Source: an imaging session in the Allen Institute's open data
# A still picture, a restless inhibitory circuit

For 36 minutes a mouse ran almost without pause in front of motionless stripes that changed only every nine seconds or so. With both picture and running so steady, the inhibitory neurons of its primary visual cortex might have been expected to settle down. They did not. About a third of them, concentrated in upper layer 2/3, surged and sank together in swings lasting several seconds, while 13 scattered cells did the opposite. Each new picture jolted this seesaw, and the final removal of the picture threw it to one extreme.

At the same time the interneurons, especially the deeper ones, held a precise record of which stripes were on the screen. That record appeared within half a second, changed form over the next few seconds and was still there half a minute later.

## The circuit and the experiment

Cortical inhibition comes from several families of cells. Parvalbumin (PV) cells inhibit the cell bodies of excitatory neurons, and somatostatin (SST) cells inhibit their dendrites. Cells containing vasoactive intestinal peptide (VIP) are common in the upper layers. They inhibit SST cells, which inhibit them in return. Earlier work shows that large, high-contrast patterns favour SST cells, whereas small or faint ones favour VIP cells (Dipoppa et al., 2018, Neuron; Millman et al., 2020, eLife).

In this four-month-old male mouse, the calcium indicator jGCaMP8s was targeted to all inhibitory families at once, with nothing to tell them apart. Every family name attached to a cell below is therefore a guess. The results describe 354 cell bodies in a column 400 µm wide, imaged about 11 times a second at eight depths from 32 to 314 µm. Activity is given as ΔF/F, the percentage by which a cell's fluorescence exceeds its baseline.

The mouse was at an early stage of a change-detection task. A stationary grating stayed on the screen until another at right angles replaced it, and a lick within a second earned water. Early licks postponed the change. There were 301 changes in an hour, 22 of them with free water and not scored. Two gratings were nominally vertical (0° and 180°) and two horizontal (90° and 270°). The members of each pair presumably differ only in where the light and dark stripes fall. The eyes and pupils could not be followed.

## 1. The cortex and the legs registered changes that went unreported

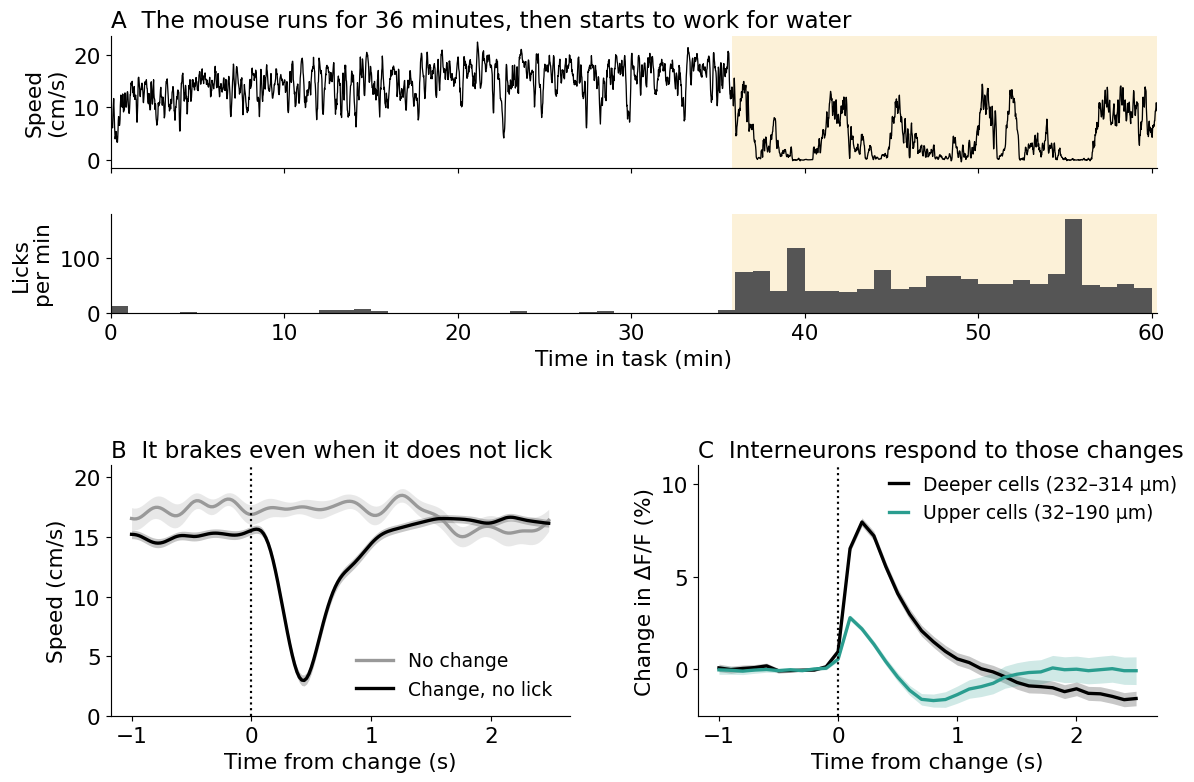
*Speed and licking through the hour, with the working period shaded (A). Speed (B) and interneuron activity (C) around changes that drew no lick. Bands in all figures are standard errors.*

The session fell into two parts. For 36 minutes the mouse ran at about 15 cm/s and licked in time for only 7 of 200 changes. Then it abruptly slowed and began to work, catching 71 of the remaining 79. It licked impulsively too, but at comparable moments without a change it did so only about 40% of the time. Unless stated otherwise, the numbers below come from before this switch, when behaviour was steadiest.

Most early misses were not failures to see. Across 179 changes with neither a lick nor a reward, average speed fell from 15 to 3 cm/s in 0.43 s and recovered within a second. The mouse at least halved its speed on 70% of these changes, and on none of 27 sham changes. That share fell from 87% at the start to 52% shortly before the switch, but the mouse was by then running faster, and it still shed about 10 cm/s per change.

The interneurons responded first. The most reliable cells reached half their peak in a median of 70 ms, and braking began at about 160 ms. In all, 7% of cells were suppressed and 69% excited (about half, if the glow of surrounding fibres is subtracted in full). Below 200 µm, 88% were excited and the average response was 7% ΔF/F. Above that depth the figures were 58% and 2%. Latency showed no steady trend with depth. Braking cannot explain the response, which was just as large later on when the mouse was standing still. Fast excitation ascending from layer 4 is the likely source.

Once the mouse was working, much the same cells responded (a correlation of 0.89 across cells). On running trials with similar waiting times, the response was about 30% larger, though lower speed or slow drift could account for that. The switch from missing to catching changes therefore probably lay in what the mouse did with a signal it already had.

## 2. Interneurons hold on to a motionless picture

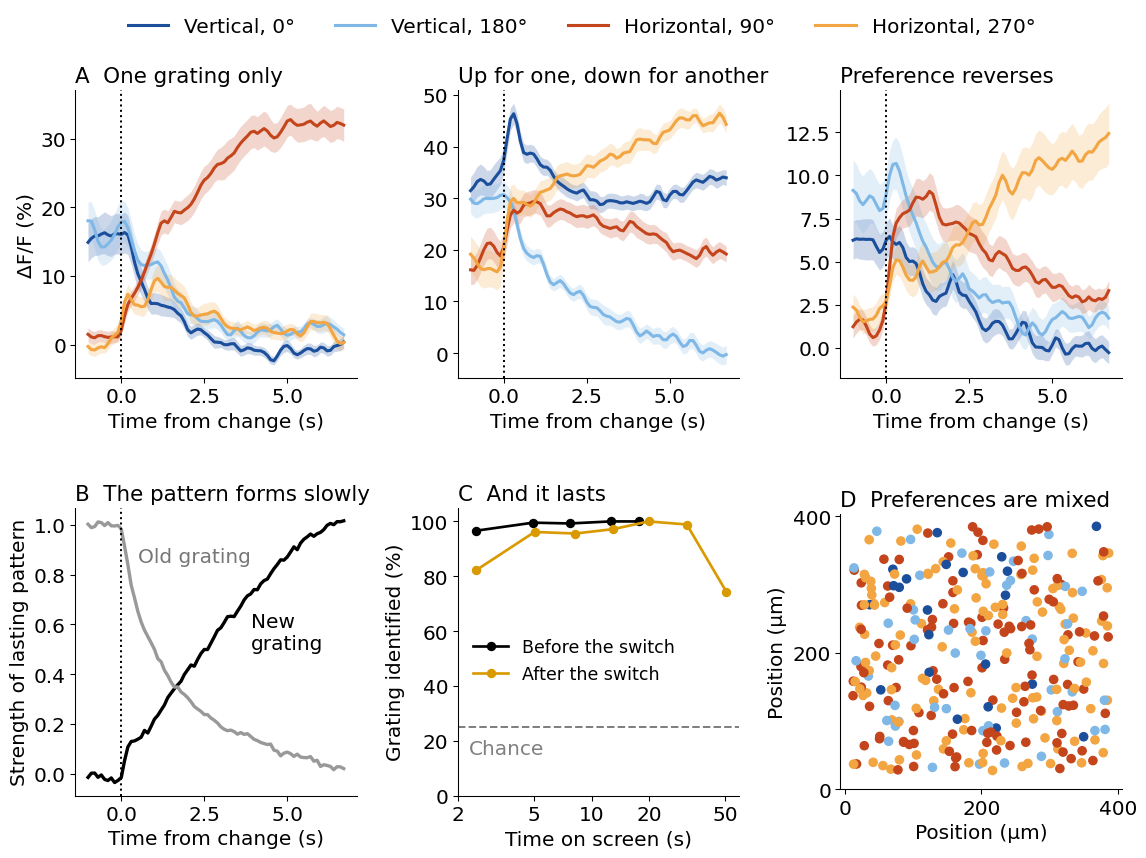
*Three clearly selective cells, whose levels before time zero reflect the preceding grating (A). Growth and decay of the lasting pattern that separates gratings of the same orientation (B). Identification of the grating from one second of activity (C). Each selective cell's preferred grating, seen from above (D).*

Four to seven seconds after a change, 89% of cells still had activity that depended on which grating was showing. With the grating sequence shifted in time, typically none did. In the median selective cell, the best and worst gratings differed by 13% ΔF/F.

The cells signalled more than orientation. Fully 81% distinguished two gratings of the same orientation, and some rose for one horizontal grating while ignoring the other. This is surprising for interneurons, which are usually thought to pool many excitatory neighbours, and pooling tends to cancel sensitivity to stripe position.

The population identified the grating on 99% of held-out presentations, and the cells at any single depth managed at least 93%. Running speed gave 26%, which is chance. The pattern learned before the switch still worked afterwards, and was 99% correct for gratings that had been on the screen for 25 to 40 s. Accuracy fell from 100% during running to 88% during stillness. Beyond 40 s it was 74%, but the errors came from just one of seven such presentations, during which the mouse stood still.

Deeper cells were the more faithful. Grating identity explained a median 33% of their variation between presentations, against 13% in the upper cells (22% without the shared swings described below). Among selective cells, 78% preferred a horizontal grating, but preferences formed no map. Neighbours within 50 µm shared a favourite 31% of the time, and cells over 300 µm apart did so 35% of the time. This mixing argues against stray screen light or a shared background glow as the source. The surrounding mesh of fibres did carry grating information, but its preferences for stripe position matched those of the cells only weakly (a correlation of about 0.3).

Probably each interneuron receives an unbalanced sample of inputs that prefer light or dark at particular places. Small eye movements during running may keep those inputs from fading.

## 3. The lasting pattern is not a prolonged first response

The first half second of activity already identified the grating on 97% of presentations. Yet the lasting pattern that separated gratings of the same orientation took 2.7 s to reach half of the strength it had at six to seven seconds. When the grating was replaced, the old pattern lost half its strength in 1.1 s.

Some of this slowness belongs to calcium, which accumulates during steady firing. Indeed, in firing estimated from the calcium signal, overall selectivity was greatest in the first second and roughly level afterwards.

What changed was which cells preferred what. Allowing for noise, preferences within a pair in the first second correlated only about 0.4 with those at six seconds, in both calcium and estimated firing. Of 107 cells with a clear preference both early and late, 20 reversed it. Simple accumulation cannot turn a preference around.

One possible explanation is that the first response reflects which parts of the picture have just brightened or darkened, while the later one reflects what remains after the strongest inputs have adapted. Slow pupil or gaze adjustments could also contribute.

## 4. Two groups of interneurons form a seesaw

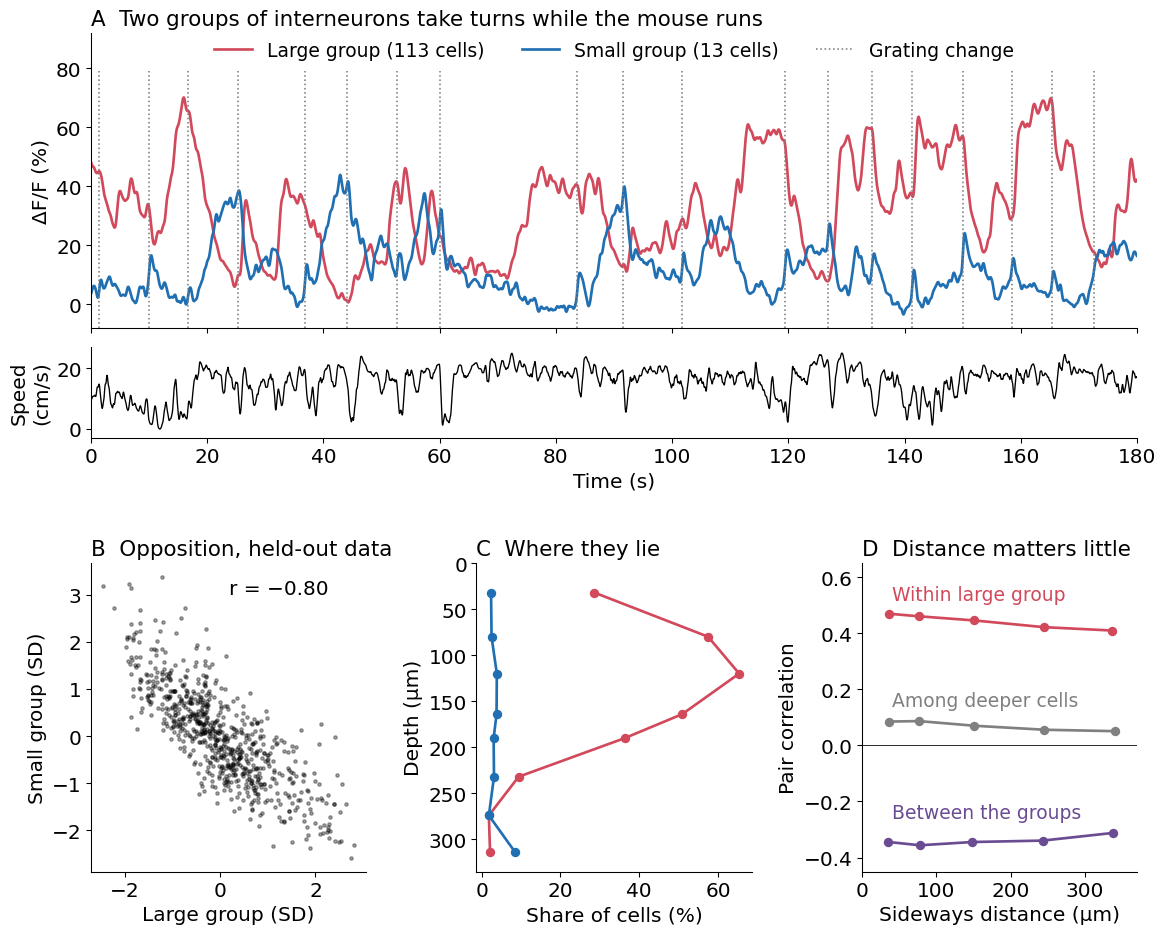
*Three minutes of activity in the two groups (A). Their opposition in data not used to choose them (B), their depths (C), and the similarity of cell pairs against distance (D). B and D exclude the average effects of grating and speed.*

Beyond the effects of grating and speed, one shared fluctuation dominated the population. It accounted for 21% of the remaining variance, five times as much as the next. A large group of 113 cells followed it closely, with correlations above 0.5. A small group of 13 opposed it, with correlations below −0.3. These groups are the two ends of a continuum, and most other cells leaned weakly towards the large one.

The swings were big and slow. The large group's average commonly ranged from 3% to 41% ΔF/F, and a given level persisted for about five seconds. Groups chosen from the first 18 minutes had a correlation of −0.80 over the next 18, or −0.56 with the effects of grating and speed left in.

The large group occupied a band. It included 58% of the cells between 80 and 164 µm deep but only 4% of those below 200 µm, and the contrast held among bright cells alone. Sideways distance mattered little. Pairs within the group correlated at 0.47 when closer than 50 µm, and at 0.41 when over 300 µm apart. The small group was scattered through all eight depths. So the whole imaged width of upper cortex swung as a unit, while deeper cells were nearly independent of each other (0.07).

The opposition was not created by subtracting background light. It was −0.66 in uncorrected fluorescence, while the backgrounds around the two groups moved together (+0.96). Nor was it a simple echo of locomotion. Speed, acceleration and unsteadiness of gait together predicted only 4% of the large group's swings. After the switch, when the mouse alternated between running and resting, running raised activity in 82% of all cells and lowered neither group's average.

Running did seem to enable the contest. The opposition remained −0.77 during those later runs, but weakened to −0.30 at rest, where it all but vanished from the uncorrected signal.

A likely mechanism is mutual inhibition between VIP and SST cells, with running supplying enough drive for the two to compete, although opposite responses to a shared input would look the same. The large group has the depth and the running response expected of VIP cells. It probably also includes other upper-layer types, such as the Sncg cells that large gratings suppress (Bugeon et al., 2022, Nature). The small group behaves like SST cells: gratings excited it, and it fell quiet without one. Models show that mutual inhibition can make a two-position switch (Hahn et al., 2022, eLife). Here, however, intermediate levels were the most common, so at the resolution of calcium imaging the balance was graded.

## 5. A new picture reshuffles the seesaw, and an old one lets it drift

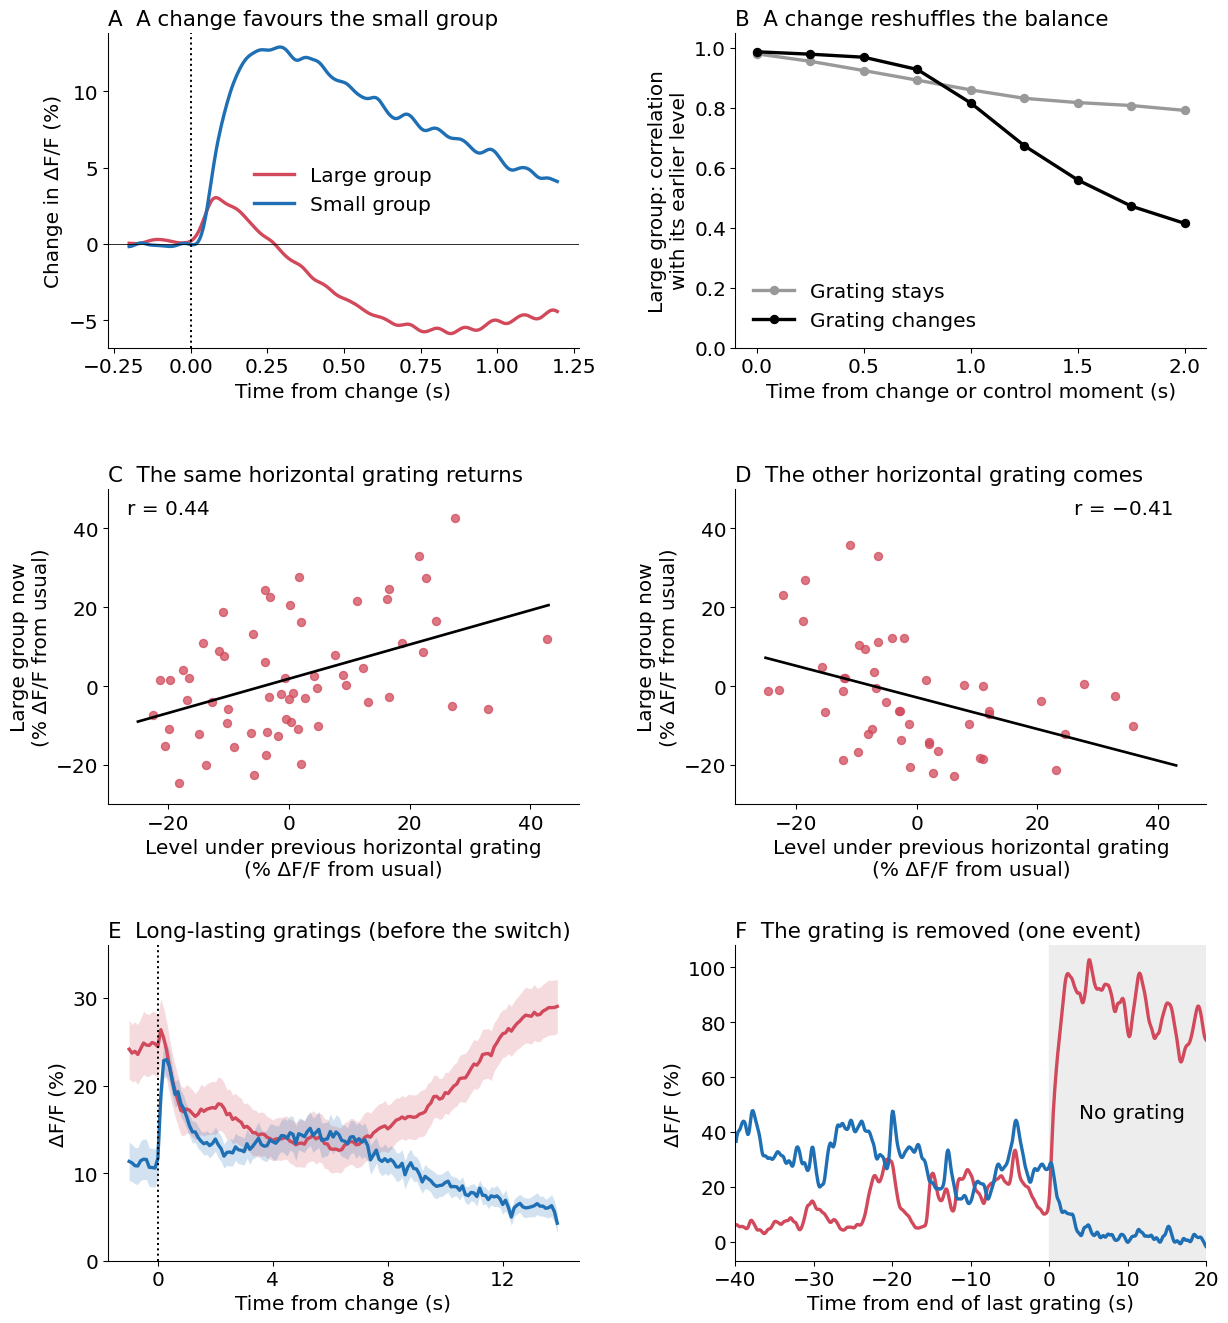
*Large group in red, small group in blue. Responses to changes (A). Persistence of the large group's level with and without a change (B). Its level under successive horizontal gratings, relative to the usual level for each (C, D). The 26 early gratings that lasted over 14 s (E). The end of the task (F).*

A change excited both groups almost together. The large group's response was small and half complete at about 50 ms. The small group reached half height at 100 ms and peaked at about 300 ms, with 12 of its 13 cells excited. As it peaked, the large group sank through its starting level. Between 0.6 and 1 s, 79 of the 113 cells were suppressed. This is the order expected if both groups receive visual excitation and the small one then inhibits the large, though timing alone cannot prove a connection.

The change also loosened the seesaw from its recent past. While a grating stayed on, the large group's level predicted its level 2.4 s later with a correlation of 0.80. Across a change, that fell to about 0.4. The group did not return to a fixed starting point, for the spread of its levels narrowed by less than a fifth. Braking was not responsible: when the mouse slowed sharply of its own accord, on 61 occasions, the correlation stayed at 0.73.

Unexpectedly, the past could resurface. Horizontal gratings came about 18 s apart, with a vertical one in between. When the same one returned, the large group tended to resume its earlier level (a correlation of 0.44 over 62 pairs). When the other one came, high tended to become low and low high (−0.41 over 48 pairs). The small group did likewise, but vertical gratings showed no such reversal. Arousal alone should not care where the stripes fall, so part of the swing is probably visual. My guess is that gaze drifts slowly up and down, changing what this patch of cortex sees in opposite ways for the two horizontal gratings.

If no change came, the balance began to drift after about seven seconds. In the 26 early presentations that lasted over 14 s, the large group rose from 14% ΔF/F at 4–7 s to 27% at 11–14 s. The small group fell from 14% to 6%. The balance moved this way in 22 of the 26, at constant running speed.

The timing is suggestive, because changes never came sooner than 6.8 s apart. In mice trained on flashed images, VIP cells ramp up when an expected image is late (Garrett et al., 2020, eLife). But ramps can also be mere recovery from the last stimulus, and they appear in untrained mice (Huang et al., 2026, Science Advances). After the switch, the same drift appeared in only 16 of 35 long presentations, no better than chance. A signal of expectation should arguably have grown once the mouse was working, although waits were then longer and less regular. Perhaps the small group's visual drive gradually adapts and releases its rivals, an effect that shows best during steady running.

## 6. Removing the picture ended the contest

The recording included only 20 s without a grating at each end of the task, so this finding rests on single events.

When the last grating disappeared, the large group leapt from 17% to 85% ΔF/F, covering half the distance in about 0.6 s, and stayed high to the end. No equally long stretch of the task had reached that level. Of its 113 cells, 111 rose, as did about 70% of the cells in neither group, though far less. All 13 cells of the small group fell, from an average of 27% to 3%. Speed rose from 5 to 8 cm/s, but faster running in the preceding two minutes had left the large group low.

A cell's part in the seesaw half an hour earlier predicted its response to the empty screen, with a rank correlation of 0.74 across all cells. The swings under a grating thus resembled partial versions of the grating's removal, as if visual drive waxed and waned. Yet the grating remained about 99% identifiable at either end of those swings, so the picture itself was never lost.

The opening period agrees only in part. The small group was nearly silent then too. But the large group rose briefly when the first grating appeared, and its decline over the following minutes cannot be separated from bleaching of the indicator. Its closing surge may therefore include a rebound from an hour of suppression, or surprise at the empty screen.

In neither empty period did the groups oppose each other from moment to moment. Their correlations were positive, at 0.34 and 0.68. The seesaw seems to need a stimulus to keep the small group active.

## What this suggests

In this one mouse, inhibition carried two slow signals at once. One differed from cell to cell, was clearest in the deeper cells, and specified the picture. The other was shared across upper layer 2/3 and depended on whether a picture was present, on how recently it had changed, and on something unmeasured, perhaps gaze as well as arousal.

If the groups are indeed VIP-like and SST-like cells, inhibition of excitatory dendrites in a running mouse would tighten at each visual change and loosen as the scene grows stale, with large swings in between. Excitatory cells were not recorded, so that consequence is a prediction. The most direct next tests are to track the eyes, to identify the 13 opposing cells molecularly, and to see whether silencing their family stops the swings of the other 113.

